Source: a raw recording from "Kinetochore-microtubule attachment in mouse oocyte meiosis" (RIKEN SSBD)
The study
The authors ask how the stability of kinetochore-microtubule attachments is controlled in space and time during meiosis I in mouse oocytes, looking at Aurora B/C kinase, the phosphatase PP2A-B56, Cdk1 and the kinetochore protein BubR1.

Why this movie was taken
It is one of a set of oocytes expressing mEGFP-BubR1, wild type or a mutant (the archive names 3A). Which form this oocyte had is not recorded; the file name says "BubR1-CAD", which is not explained. Left: fluorescence, maximum projection of 17 confocal planes 1.5 µm apart; green is mEGFP-BubR1, magenta is H2B-mCherry (chromosomes). Right: transmitted light, middle plane only. 0.068 µm per pixel, field 30 µm. 65 frames about 15 min apart, 0 to 958.5 min; 18 are missing and black. The meiotic stage at the start and any treatment are not recorded. Whole-field jumps are probably microscope re-centring. Images are smoothed, gamma 0.8, fixed contrast per channel, so a weak channel may show mostly background; bleaching is uncorrected. Projection hides depth. Nobody chose this recording for what it shows, so it may be uneventful.

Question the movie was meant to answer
Where is mEGFP-BubR1 relative to the chromosomes, and how do its signal and the chromosomes change over time?

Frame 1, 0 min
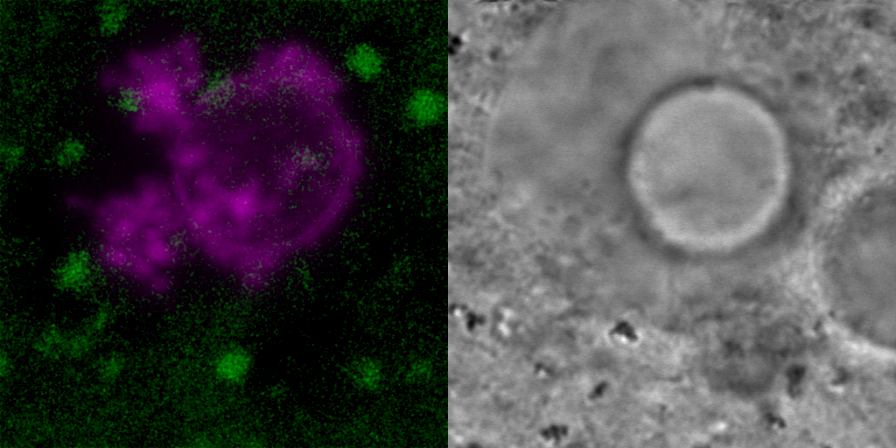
This is a mouse oocyte still in prophase I arrest, or only just leaving it, with its nucleus (the germinal vesicle) apparently intact. In transmitted light, smooth nucleoplasm with a curved edge stands out from granular cytoplasm and surrounds a large nucleolus about 10 µm across. H2B-mCherry shows chromatin wrapped around that nucleolus as a rim, with further clumps beside it; no individual bivalents are resolved. Chromatin gathered around the nucleolus is typical of fully grown oocytes competent to mature.

When such oocytes resume meiosis, Cdk1 activation breaks down the nuclear envelope, chromosomes condense, and a spindle assembles without centrosomes. Kinetochores must then bind microtubules: Aurora B/C destabilises attachments, while BubR1 recruits PP2A-B56, which opposes that phosphorylation. BubR1 also supports the checkpoint that delays anaphase. The movie asks when mEGFP-BubR1 reaches kinetochores and how long it stays, although the form expressed here is unknown.

For now mEGFP-BubR1 is faint and mainly cytoplasmic, and the area around the chromatin is dark, as expected if the envelope keeps it out. It forms no paired kinetochore spots. The round cytoplasmic patches, roughly 2 µm wide, could be protein aggregates or autofluorescent bodies; the few dim patches overlapping chromatin may lie above or below it in the projection.

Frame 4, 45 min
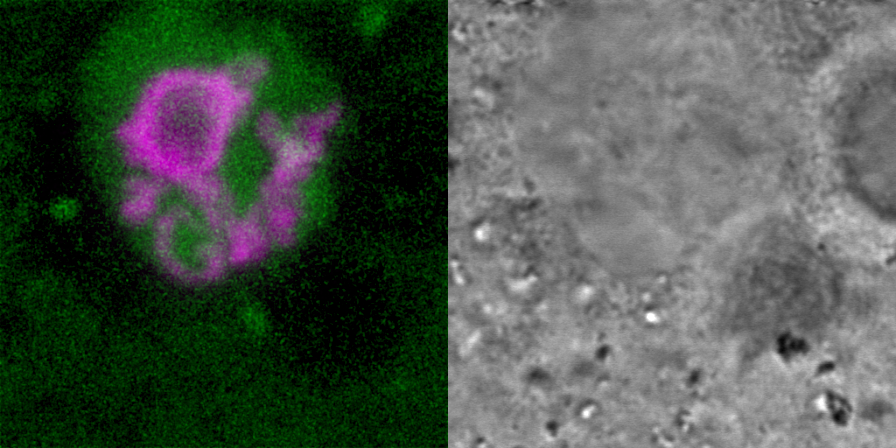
The oocyte has resumed meiosis: its germinal vesicle is breaking down, or has just done so. The nucleolus was intact at 30 min but is no longer visible in transmitted light at 45 min, and the nuclear edge has lost its sharp outline, so the change took no more than about 15 min. Cdk1 activation is the probable driver, dismantling both the lamina and the nucleolus.

The chromatin has condensed from a diffuse shell into a brighter, tighter ring about 7 µm across, with thick looped clumps attached. The ring probably still encloses nucleolar remnant, since mEGFP-BubR1 is weaker inside it.

mEGFP-BubR1 now fills the former nuclear space, which supports the earlier idea that the envelope had kept it out. It exceeds the cytoplasmic level, so free mixing alone does not explain it; nuclear binding partners, import through a leaking envelope, or exclusion of organelles from this region could contribute. It overlaps chromatin only diffusely, with no clear kinetochore spots yet.

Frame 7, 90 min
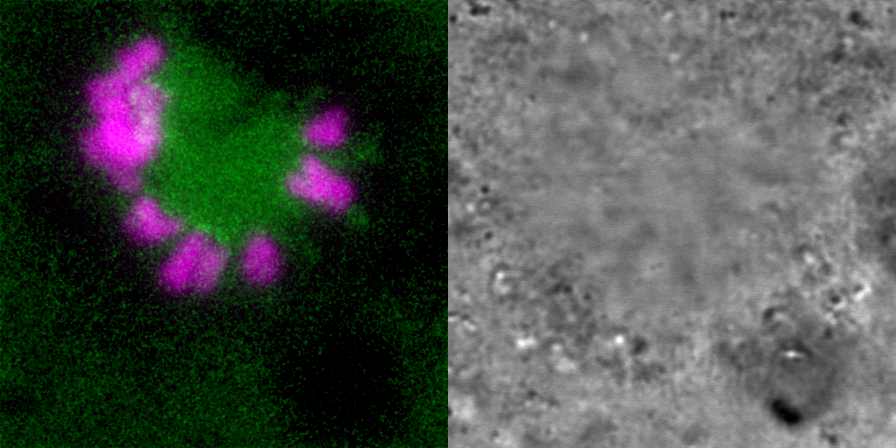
The chromosomes have condensed into compact bodies and moved to the outside of a central zone, which fits early prometaphase I. The ring around the nucleolus and its looped strands are gone. In their place, clumps about 2–4 µm long, probably one or a few bivalents each, form an open arc, with one large cluster still unresolved at one end.

In other mouse oocytes, microtubules first form an apolar ball-shaped spindle that later becomes bipolar (PMC12214816), and chromosomes spread over its surface before forming a belt. That probably happened here, though microtubules are unlabelled.

mEGFP-BubR1 has drawn in from the whole former nucleus to this zone, roughly 11 by 15 µm, where it stays diffuse, perhaps through spindle association or organelle exclusion. Some chromatin carries hazy BubR1 signal with a few specks, strongest on the inner side of the large cluster, but distinct kinetochore pairs are absent. Other oocytes of the same set show bright kinetochore spots in early prometaphase, so the weak marking here could reflect a mutant form, or kinetochore signal partly buried under the diffuse pool.

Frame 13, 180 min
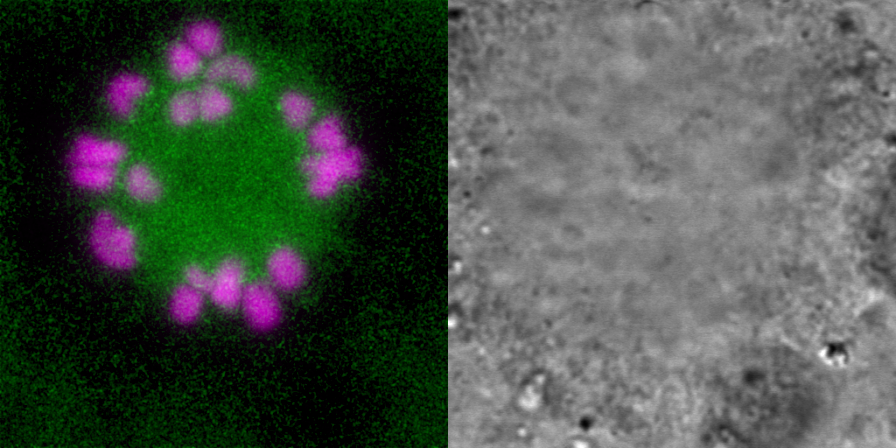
The oocyte has arranged its chromosomes into a nearly complete ring, consistent with the prometaphase belt known from other mouse oocytes, here seen roughly end-on. Chromosomes spread over a whole sphere would partly project across the middle, yet the centre stays empty. The large cluster loosened from 105 min and had mostly resolved by 150 min, filling the open side of the arc; movement then slowed. Roughly 17–20 compact, often two-lobed bodies are now distinguishable, close to the 20 bivalents expected. Growing microtubules probably carried them outward, along the surface of a spindle that is still broadening.

The mEGFP-BubR1 zone has rounded out and widened to about 16 µm, filling the ring. A darker surrounding shell may hold crowded organelles; in other mouse oocytes a vesicle layer and then mitochondria wrap the meiosis I spindle (PMC6959240). That would favour exclusion as one reason BubR1 looks concentrated inside.

Weak BubR1 specks recur at the chromosome edges, mostly those facing the centre, from 105 min. Over 105–180 min they are about three times as dense there as elsewhere in the outer part of the zone, so they probably mark kinetochores. They are far fainter and fewer than the kinetochore spots of other oocytes in this set, and they form no consistent pairs, though an end-on view would stack a bivalent's two kinetochores.

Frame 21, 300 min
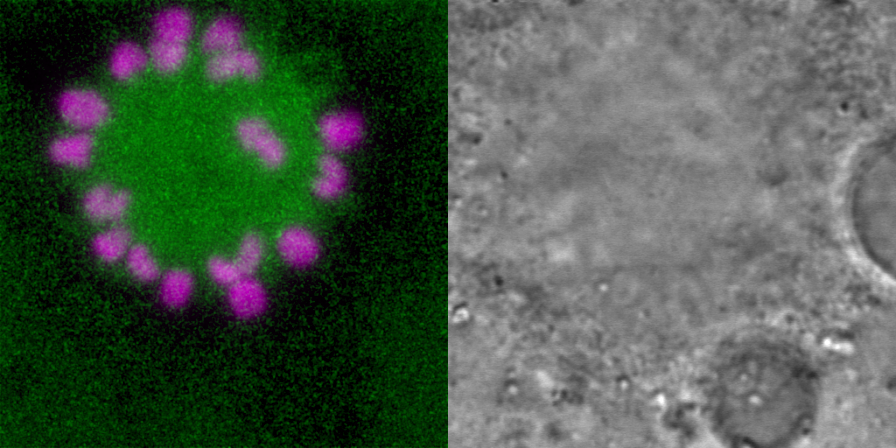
The oocyte remains in prometaphase I, adjusting its chromosome arrangement without visibly forming a flatter plate or entering anaphase. The belt stays about 20 µm across, but crowded groups on opposite sides loosen and the bivalents become more evenly spaced. Several paler bivalents move inside the outline around 225–255 min; most rejoin or approach it by 300 min, leaving one clearly inside. These may lie at another depth on the spindle surface rather than within it.

One body shows a central hole at 195–225 min, as expected for a ring bivalent whose homologues are joined by crossovers near both ends. Similar oocytes spend hours correcting attachments before stable biorientation, so continuing motor forces and attachment turnover probably drive this reshuffling. The end-on view hides spindle lengthening and stretch between homologues.

mEGFP-BubR1 still fills the spindle region diffusely. The weak specks at inner chromosome edges are still detectable at 195 min, but by 255–285 min they are no more frequent there than elsewhere in the zone. Other oocytes of this set also lose kinetochore BubR1 as meiosis I proceeds, as expected when attachments mature, but here the starting signal is so weak that its loss is only tentative.

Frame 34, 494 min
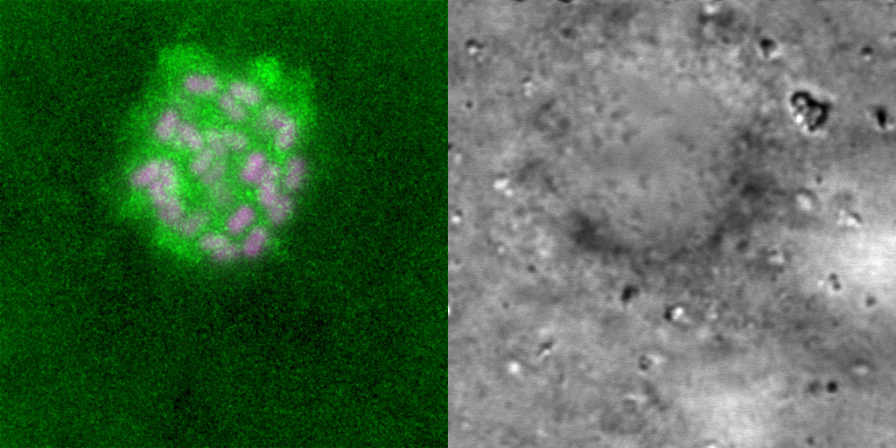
By 494 min the oocyte has most likely separated its homologues and is in anaphase I, viewed roughly along the spindle axis, though the onset fell in the unrecorded stretch after 404 min. Before that, bivalents were moving inward: one lay inside the belt at 300 min, about four or five by 389–404 min, as expected for a belt filling into a metaphase I plate seen end-on. Now the chromosomes crowd into a group about 12 µm across, against about 20 µm before. About 25 sharp bodies and a few blurred ones are present, each roughly 2 µm long and mostly dumbbell-shaped, as expected for half-bivalents with two sister chromatids. That exceeds the 20 in one anaphase set, so part of the partner set probably overlaps it at another depth. Total H2B-mCherry is about two-thirds of its 404 min level, also between one set and two. Spindle narrowing without anaphase would leave 20 larger bivalents and is less likely.

Transmitted light shows a smooth, rounded, organelle-poor region around this group, matching the spindle region marked by mEGFP-BubR1. BubR1 is brighter around and between chromosomes, extending in lobes beyond them, without kinetochore pairs. It may bind spindle or membrane-rich material here; changed depth could add brightness.

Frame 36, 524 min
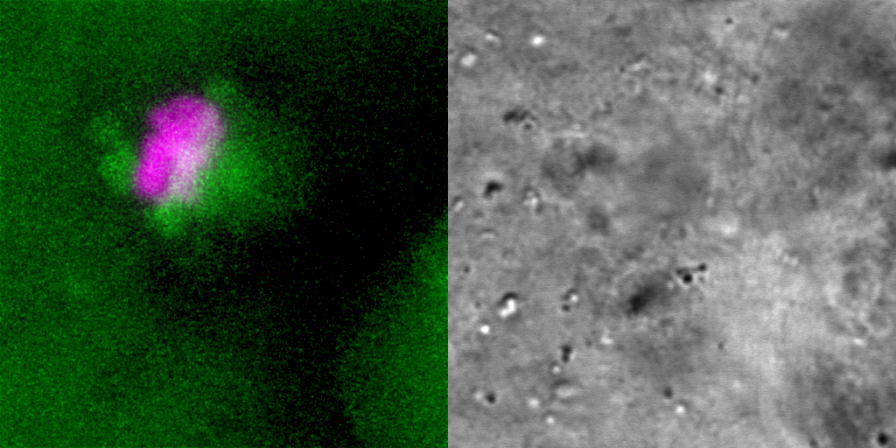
The oocyte has packed this chromosome set into one compact mass, as expected in telophase I after the anaphase suggested at 494 min. The separate bodies have given way to a dense clump roughly 7 by 5 µm, with a paler lobe along one side. Chromosomes usually bunch like this as spindle poles gather them. Total H2B-mCherry is now about half its prometaphase level, which favours one set seen obliquely over two overlapping sets, although packing also lowers a projected total.

mEGFP-BubR1 has dimmed and withdrawn from around the chromosomes. Most of it forms a wedge on one face of the chromatin, tapering away from it, with small lobes on the other face. In other oocytes of this set the same one-sided dome appears right after the homologues separate and faces the polar body, so the wedge is probably the central spindle. No kinetochore pairs appear.

A nearly BubR1-free gap separates this cytoplasm from the curved edge of a second BubR1-carrying cell. The gap may be the space between the oocyte and its polar body, but that cell's chromosomes are out of view and no furrow is clear in transmitted light.

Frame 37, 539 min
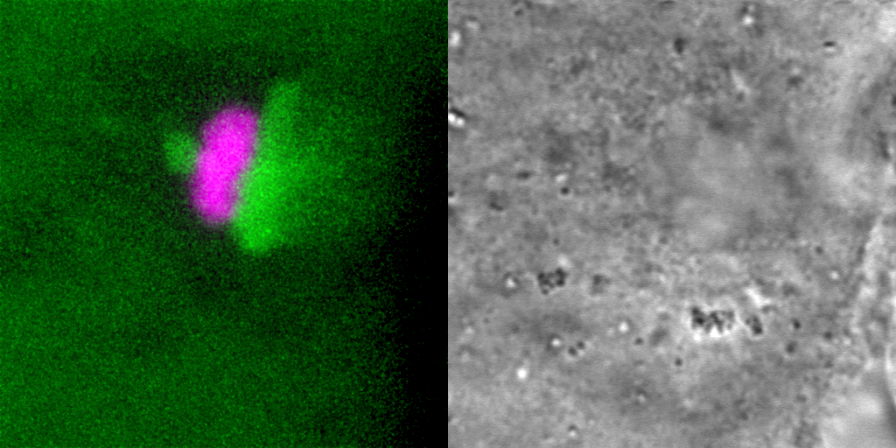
The oocyte has gathered this chromosome set into one smooth bar, roughly 8 by 3 µm, and the paler lobe alongside it is no longer separate. That fits a telophase I set seen side-on, now more clearly because the oocyte or spindle has probably turned relative to the view. The partner set is still not identifiable, so completion of division is inferred rather than seen.

mEGFP-BubR1 forms a zone about 12 µm long against the face nearer the oocyte edge, and a small ball, about 2 µm, on the opposite face. The larger zone overlaps smooth, organelle-poor cytoplasm in transmitted light, so it is probably the central spindle, with the ball at the inner pole. A metaphase plate would usually have more similar half-spindles on its two sides. BubR1 borders the bar without forming kinetochore spots.

This zone is brighter than at 524 min, so BubR1 is still present at the spindle in telophase; orientation or depth may explain the earlier dimming.

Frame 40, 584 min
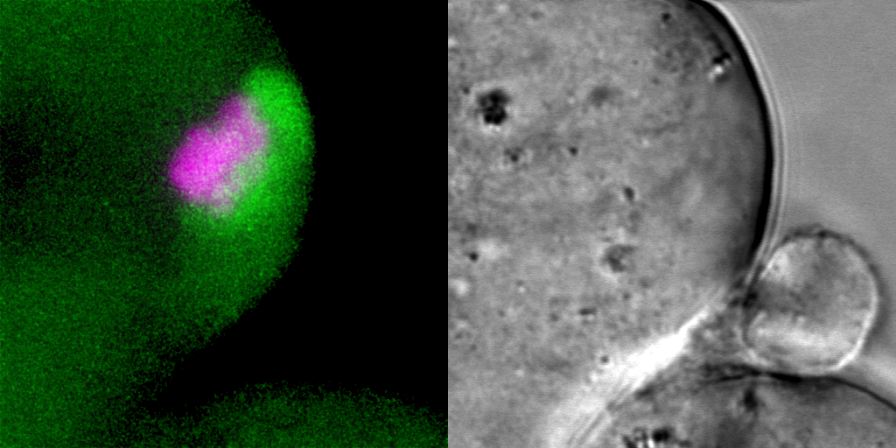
The oocyte now has its telophase chromosomes and the adjoining BubR1 zone tucked just beneath the cortex, probably partly through spindle movement toward the surface, although the oocyte has also turned or shifted in view. The apparent chromatin-to-edge gap falls from roughly 9 to 3 µm, mostly by 554 min, and mEGFP-BubR1 is compressed into a cap filling it; the small inner ball fades and has disappeared. The cell surface here curves with a radius of about 13–14 µm, far tighter than a whole oocyte, so actomyosin may be raising a bulge.

The chromatin changes from a bar to a lobed mass overlapping the cap, probably because it is tilted, and BubR1 still forms no kinetochore spots.

No second chromosome set lies beyond the cap. This does not exclude a central spindle remnant, because the partner set could already lie in another cell: a second BubR1-carrying cell abuts this one across a narrow cleft, with its chromatin out of view. Telophase I therefore remains the best reading, but no furrow is seen closing. The 9 µm sphere outside lacks both markers, so it is more likely a somatic cell or fragment than this oocyte's polar body.

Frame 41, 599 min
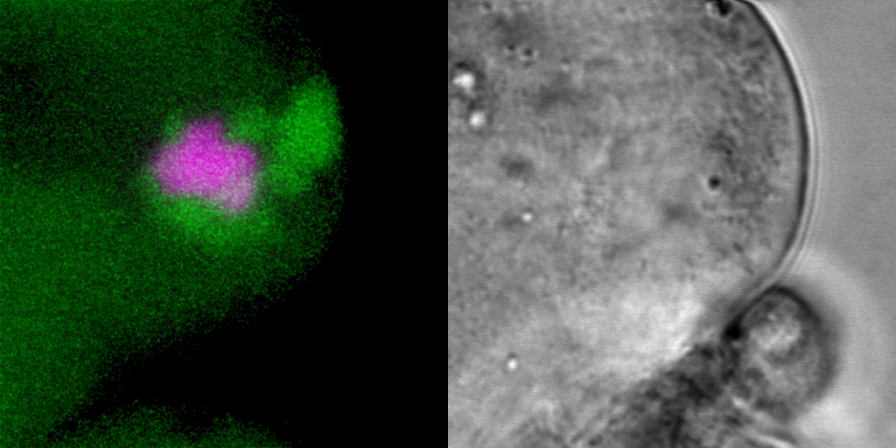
The oocyte's mEGFP-BubR1 zone is drawing out into two pools. One stays as a cap about 7 µm long against the cortex, while the other forms a broken halo around the chromosomes; a dimmer strip lies between them but still bridges them at one side. The chromatin remains a single lobed mass about 7 µm across, but its gap from the cell edge has widened from roughly 3 to 5–6 µm, so either the chromosomes moved inward, the cortex bulged, or the oocyte turned.

The inner halo is probably spindle-associated BubR1 re-forming around the chromosomes. The outer pool may be what is left of the central spindle, or a separate cortical domain. Simple organelle exclusion explains the cap less well, because granular cytoplasm now lies there in the middle plane, although the projection could combine different depths.

The cap contains no chromosomes and no furrow is clear. Total H2B-mCherry stays below half its prometaphase level, which still favours a single set left after anaphase I. BubR1 still forms no kinetochore spots.

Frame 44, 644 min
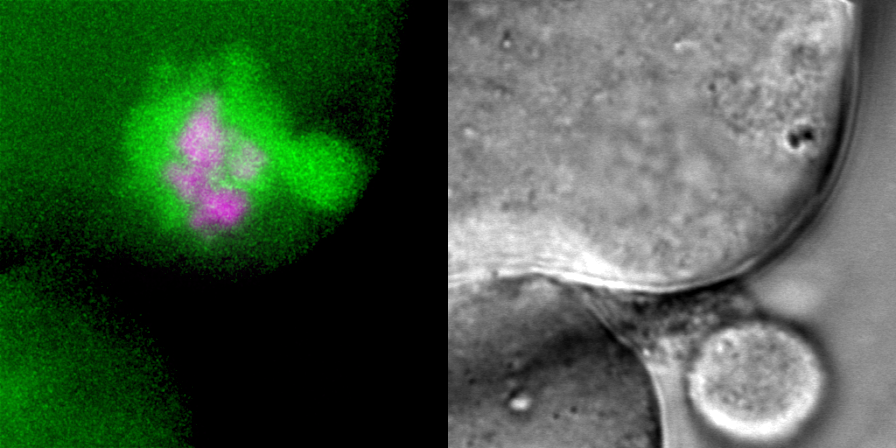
The oocyte is loosening its compact chromosome mass while mEGFP-BubR1 builds up around it, as expected if a new spindle is forming after anaphase I. At 614 min the chromatin was still one mass; by 644 min it has opened into about four lobes, 2–4 µm wide, with gaps between them. The surrounding BubR1 zone has brightened and grown to roughly 11 by 13 µm. In other mouse oocytes, Cdk1 activity falls at anaphase I and rises again toward metaphase II (PMC12214816), and chromosomes spread onto a new spindle without reforming a nucleus. Total H2B-mCherry is still about half its prometaphase level, so a disorganised meiosis I spindle holding all the chromosomes is less likely; turning may add to the apparent opening.

The cortical BubR1 pool has rounded into a ball about 5 µm across, joined to the inner zone by a thick neck. The ball may be a central-spindle remnant.

A second cell carrying mEGFP-BubR1, whose edge had been in view on and off since 524 min, is now sharply bounded alongside. The division partner is the simpler explanation, but a neighbouring oocyte is possible while its chromosomes are out of view. Kinetochore spots remain absent.

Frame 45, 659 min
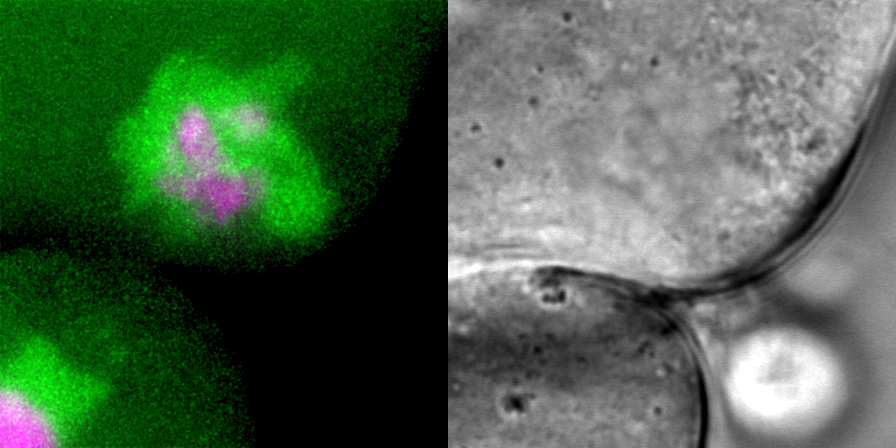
The oocyte region followed so far keeps its chromosomes in a loose cluster, while the cortical mEGFP-BubR1 ball merges broadly with the zone around them. The neck has widened into a thick lobe, giving one irregular domain about 13 µm across with pointed projections. That suits a shared spindle-associated or organelle-poor compartment, but a tidy bipolar meiosis II spindle is not evident.

The second cell proves to have its own chromatin, a bright, smooth mass cut off by the field edge, with BubR1 on its outer flank. It probably came into view as the cells shifted by about 3–4 µm. The two cells press together without an obvious thick zona between them, which favours sisters from a meiosis I division. Neighbouring zona-free oocytes remain possible, and neither cell is fully visible.

If they are sisters, their chromosomes differ, compact in one and loosened in the other, as oocyte and polar body sets can. BubR1 borders the chromatin in both, without kinetochore pairs.

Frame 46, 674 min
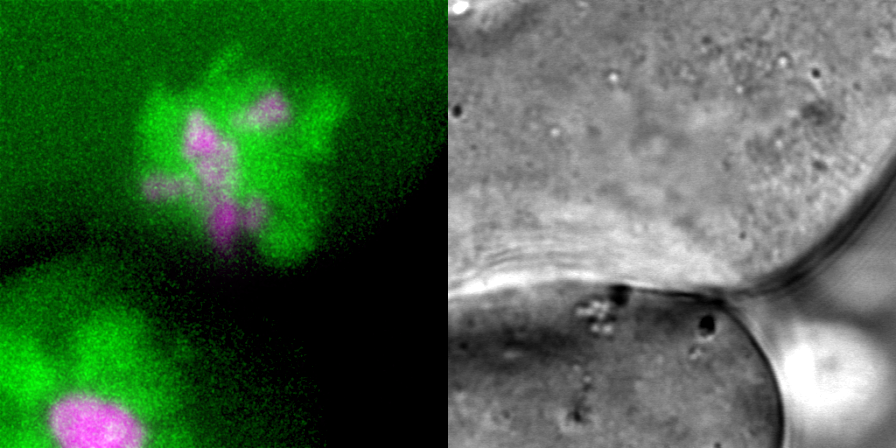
The followed set of chromosomes keeps scattering within its BubR1 zone, as in early assembly of a meiosis II spindle, or in a disorganised one. The loosened cluster has spread from roughly 7–8 to 10 µm across. One small group now lies apart toward the interior side and another has moved further out, leaving an elongated central file; some of this could come from turning. mEGFP-BubR1 has broken into blunt lobes and fingers between and beyond the chromosomes, with no bipolar outline. These may be microtubule bundles or membrane-rich, organelle-poor cytoplasm. The cortical ball is distinct again, so its merging at 659 min was partial or a matter of viewpoint.

The neighbouring cell, displaced by about 5 µm, now shows its chromatin whole: a smooth, compact oval about 6 by 4.5 µm, with large BubR1 lobes beside it. The cell spans over 20 µm even cropped, so a sister would be a large polar body; a neighbouring oocyte remains possible. Neither set shows kinetochore pairs.

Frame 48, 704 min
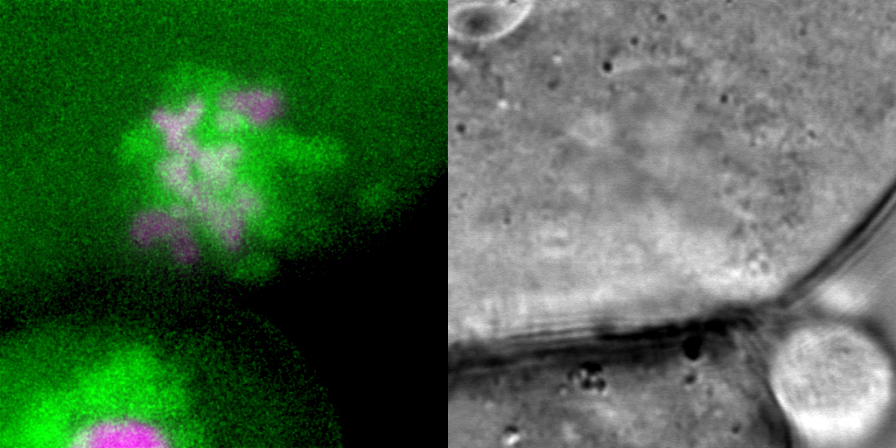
The followed set of chromosomes has spread further without forming a plate, which fits a meiosis II spindle still assembling or one that cannot align its chromosomes. The elongated central file has opened into a looser network of paler bodies, with two stronger groups at opposite ends and a greatest span of about 13 µm, up from about 11 µm. Motor forces and unstable attachments could disperse them this way, although rotation may add to the change.

mEGFP-BubR1 has lost its deep gaps and forms a more continuous zone of about the same brightness, overlapping the central chromosomes. The two outer groups lie at or beyond its edge with little BubR1 on them, so BubR1 still follows the spindle region or organelle-poor cytoplasm rather than kinetochores. The cortical ball has shrunk to a faint patch, as a temporary midzone remnant might, or has turned out of view.

The neighbouring cell shifted by about 2 µm and keeps its visible chromatin compact, capped by BubR1. The contrast between the cells persists, but their relationship remains unproven.

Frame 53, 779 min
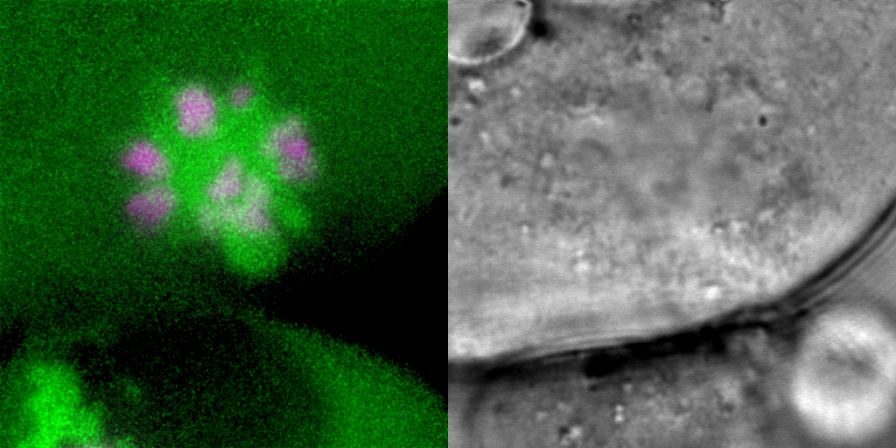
The followed chromosomes have gathered into separate compact clumps around the mEGFP-BubR1 zone instead of aligning on a plate. The loose network coarsened from 719 min, and by 764 min it had resolved into about five outer bodies, mostly 2.5–3 µm wide, plus a lobed cluster overlapping the zone. The layout then barely changed to 779 min. There are fewer bodies than the roughly 20 dyads expected after meiosis I, so most probably hold several chromosomes.

BubR1 fills the space between them, resembling the early prometaphase spread over a spindle. A disorganised or multipolar spindle could equally hold such clumps; the persistent lack of a plate makes orderly meiosis II assembly less convincing. No kinetochore spots appear. A BubR1 lobe toward the neighbouring cell, nearly lost by 734 min, has regrown to about 4 µm, so its fading was not lasting.

The neighbour has shifted or turned, taking its chromatin out of view. Its BubR1-poor region looks granular in transmitted light, favouring crowded organelles over a vacuole.

